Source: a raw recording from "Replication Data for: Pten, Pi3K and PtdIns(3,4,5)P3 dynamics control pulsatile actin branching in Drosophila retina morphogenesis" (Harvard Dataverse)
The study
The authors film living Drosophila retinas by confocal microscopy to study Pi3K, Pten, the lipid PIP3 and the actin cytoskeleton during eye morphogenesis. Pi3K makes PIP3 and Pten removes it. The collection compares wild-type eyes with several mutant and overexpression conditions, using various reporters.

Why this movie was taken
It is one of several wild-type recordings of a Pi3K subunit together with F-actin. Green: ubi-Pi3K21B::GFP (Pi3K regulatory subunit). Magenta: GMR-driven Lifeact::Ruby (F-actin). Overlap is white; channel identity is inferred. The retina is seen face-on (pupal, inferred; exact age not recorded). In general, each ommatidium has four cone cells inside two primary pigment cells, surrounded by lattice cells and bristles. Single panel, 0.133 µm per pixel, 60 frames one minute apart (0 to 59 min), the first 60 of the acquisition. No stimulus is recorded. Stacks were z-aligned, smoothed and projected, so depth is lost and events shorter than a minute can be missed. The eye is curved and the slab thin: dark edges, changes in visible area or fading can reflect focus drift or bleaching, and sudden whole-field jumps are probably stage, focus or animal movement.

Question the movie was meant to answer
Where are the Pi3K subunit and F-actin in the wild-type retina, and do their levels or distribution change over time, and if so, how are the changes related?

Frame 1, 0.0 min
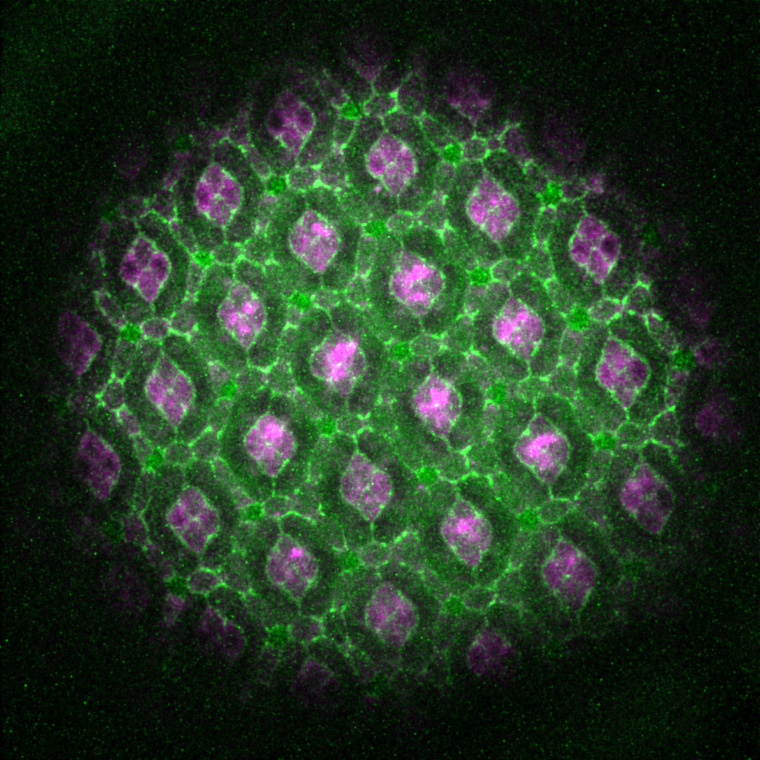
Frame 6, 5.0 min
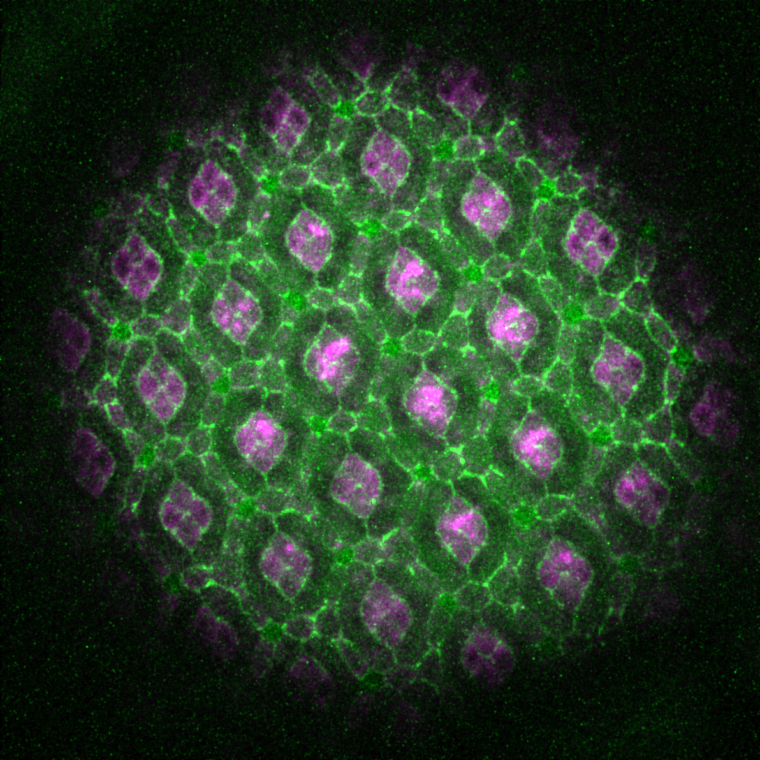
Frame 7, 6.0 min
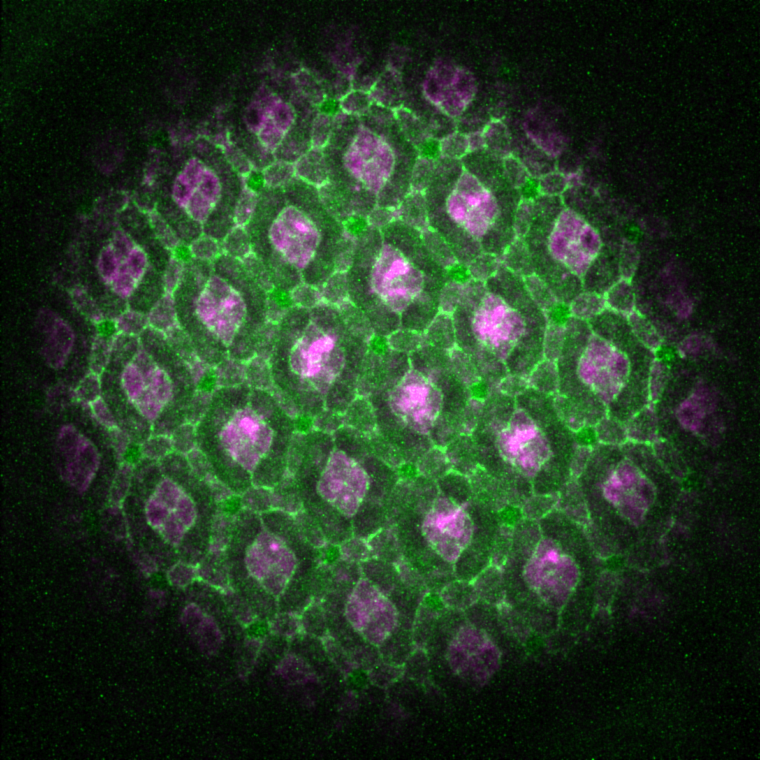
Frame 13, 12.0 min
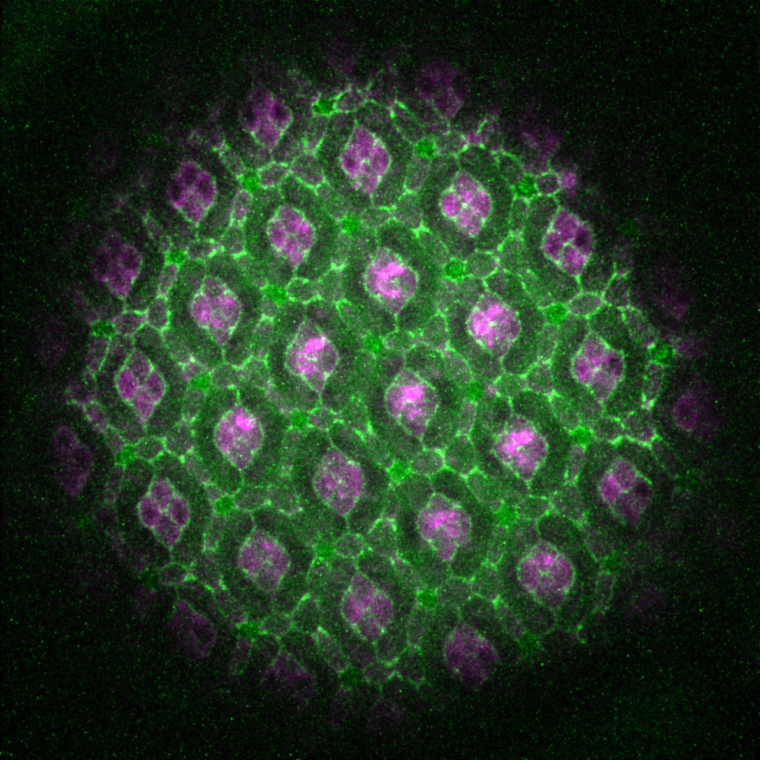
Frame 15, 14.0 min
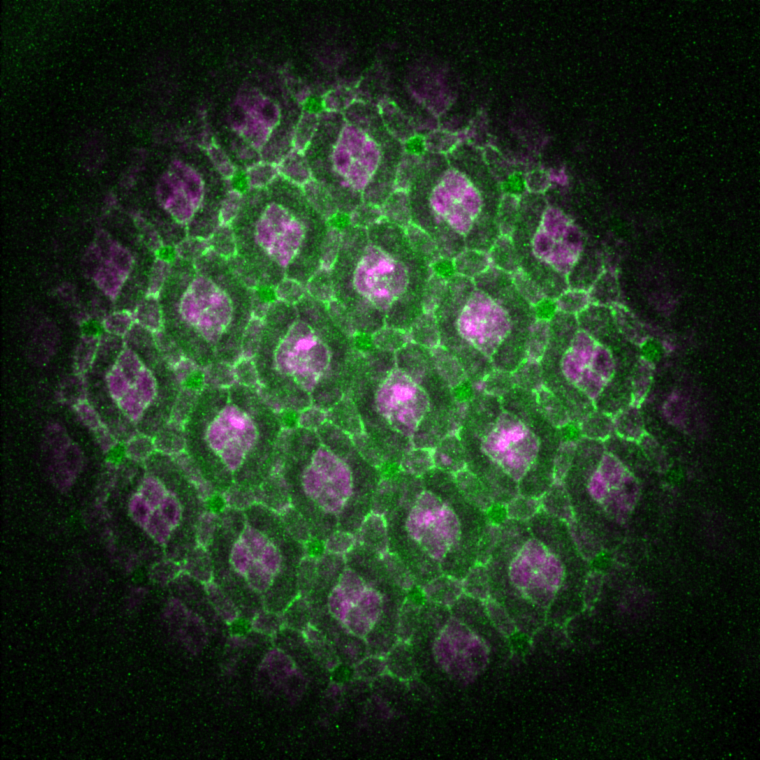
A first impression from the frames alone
Pi3K21B and F-actin rise and fall together in individual lattice cells, with neither leading. Few pairs of events are obvious by eye. With regional changes removed, my measurement recorded in the notes gives a cell-by-cell correlation of about 0.45 in the same minute and zero for unrelated cells. A second wild-type recording, measured in small windows, gives about 0.5. Medial-apical actomyosin pulses are established in these cells, so the inference is that the regulatory subunit may gather and disperse with local actin cycles faster than one-minute sampling can order. Membrane and cortex stacking at a shrinking contact or apex would give the same result without any signalling. A shared focus shift is unlikely to be the whole cause, because bristle-patch Pi3K21B follows nearby lattice Lifeact only weakly (about 0.1, against 0.36 for lattice Pi3K21B in the same places).

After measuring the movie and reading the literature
Pi3K and actin co-vary tissue-wide, cause untested
In three living fly eyes the Pi3K subunit and actin signals brighten and dim together within lattice cells, but similar agreement appears in pigment cells, cone cells and, in the two eyes tested, bristles and random patches, so it is not evidence of Pi3K gathering with lattice actin pulses; a neutral membrane marker, which would settle the cause, was not available.

First, the limit: no movie with a neutral membrane marker was available, and contact length and apex height were not measured. What follows tests where the correlation occurs, not what causes it.

Lattice cells of the pupal fly eye contract in pulses of apical actin, and the question is whether the Pi3K subunit gathers with that actin. The first reader's correlation of about 0.45 is real: 0.43, 0.39 and 0.40 in 63, 63 and 83 lattice cells, in 3 of 3 wild-type movies, about zero for unrelated cells, with a peak at zero lag (22, 30). It survives removing jump frames (39) and adjusting for area (22).

It is not confined to lattice cells. Primary pigment patches give 0.46–0.56 and cone cells 0.35–0.38 in 3 of 3 movies (30). In the two movies tested with fixed windows, bristles (0.34/0.40) and random tissue (0.29/0.30) exceed lattice centres (0.15/0.12) (39). The reader argued against focus because bristle Pi3K21B follows nearby lattice Lifeact weakly. I reproduce this (0.08/0.14), but it compares two places; a bristle's own channels correlate 0.37/0.43 (29). That control excludes regional focus only.

Within lattice cells the correlation is junctional (0.43–0.45) and weak medially (0.20, 0.10, 0.07). In 96, 91 and 82 medial pulses Lifeact rises about 16–22% and area falls 3–5%; medial Pi3K21B rises 3% in this eye and not detectably in the other two. Junctional Pi3K21B rises 1.5–4.5% in all three (30).

Several results go against a simple shared gain. Green changes are much smaller than red ones (whole-region log slopes 0.22–0.51, not 1). Pigment patches do show Pi3K21B rising with Lifeact pulses (+0.046/+0.030). Lattice junctions couple more than cone junctions in 3 of 3 movies and more than pigment junctions in 2 of 3. Noise lowers the medial value in this movie: corrected, it is 0.58, near pigment's 0.61 (30). Genuine association in every cell type therefore stays open.

The deposited data are smoothed z-projections, so height and tilt changes can enter both channels, and projection could have produced much of this. Ruby-to-GFP bleed is small (25); GFP-to-red is not excluded. Only the first 38 frames of one movie were usable.

I therefore call a projection or geometry common mode the likeliest cause (about 0.55, inferred), and recruitment specific to lattice pulses unsupported. Actin pulses in lattice and pigment cells are known (PMC12848579; 32, 38). The source paper shares the topic by title (5) but could not be read (33). Its use is as a caution: a co-localised control must be read at the same place.

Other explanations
1. Genuine Pi3K–actin association in every cell type, including junctions. Not excluded; looks the same without a neutral marker. For: pigment-patch medial pulses carry Pi3K21B (+0.046/+0.030; 30), and slopes below 1. About 0.25.
2. Pi3K21B recruitment specific to lattice actin pulses. For: main movie medial +0.034; junctional green tracks medial Lifeact 0.32/0.30/0.23 (39). Against: no detectable medial rise in 2 of 3 movies; coupling not lattice-specific. About 0.08.
3. GFP bleed into red. Not excluded; bristle red follows bristle green (29). About 0.1 as the main cause. Ruby into GFP is small (25).
4. Regional focus or stage jumps. Against: unrelated and nearest-cell pairs about 0 (22); unchanged without jump frames (39). The reader's bristle argument tests only regional focus, because it compares two different places.
5. Residual motion or segmentation jitter. Fixed windows give 0.29–0.48 in random tissue without segmentation (39), but residual motion also affects these, so a contribution is not excluded.

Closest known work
PMC12848579 (passages opened, 32 and 38), the nearest opened: lattice-cell medial-apical actomyosin pulses from ~26 h APF, lattice junctions oscillate, and primary pigment cells pulse medially. Same: pulses with cell shrinkage. Differs: the words Pi3K and Pten were matched only in its reference list. Left over here: the per-cell co-variation of Pi3K21B and Lifeact and its presence in other cell types, whose novelty cannot be judged without the source paper.
Malin et al. 2024 Dev Cell (source): not available.
PMC10737437, PMC8908789, PMC5856465: tried, not in the open collection (34–36); known only as citations.

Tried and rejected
Free optical flow distorted cell interiors (13–15); replaced by a polynomial warp (16–19). Movie_2 registration lost lock after frame ~50 at first (18) and the kept version faded later, so only 38 frames were used (19, 28). The automatic bristle class found none (22, 28); bristles were picked from the mean image (29, 39). One control run returned nothing (37) and was repeated smaller (39). The pulse table for movie_2 pigment patches was cut off in the printout (30) and is not used numerically. Lag-1 noise-corrected correlations for whole cells, lattice against pigment: 0.66/0.63, 0.39/0.57, 0.53/0.53; they do not rank the classes consistently (30). Not done: simulated null, contact length, inert-marker control.

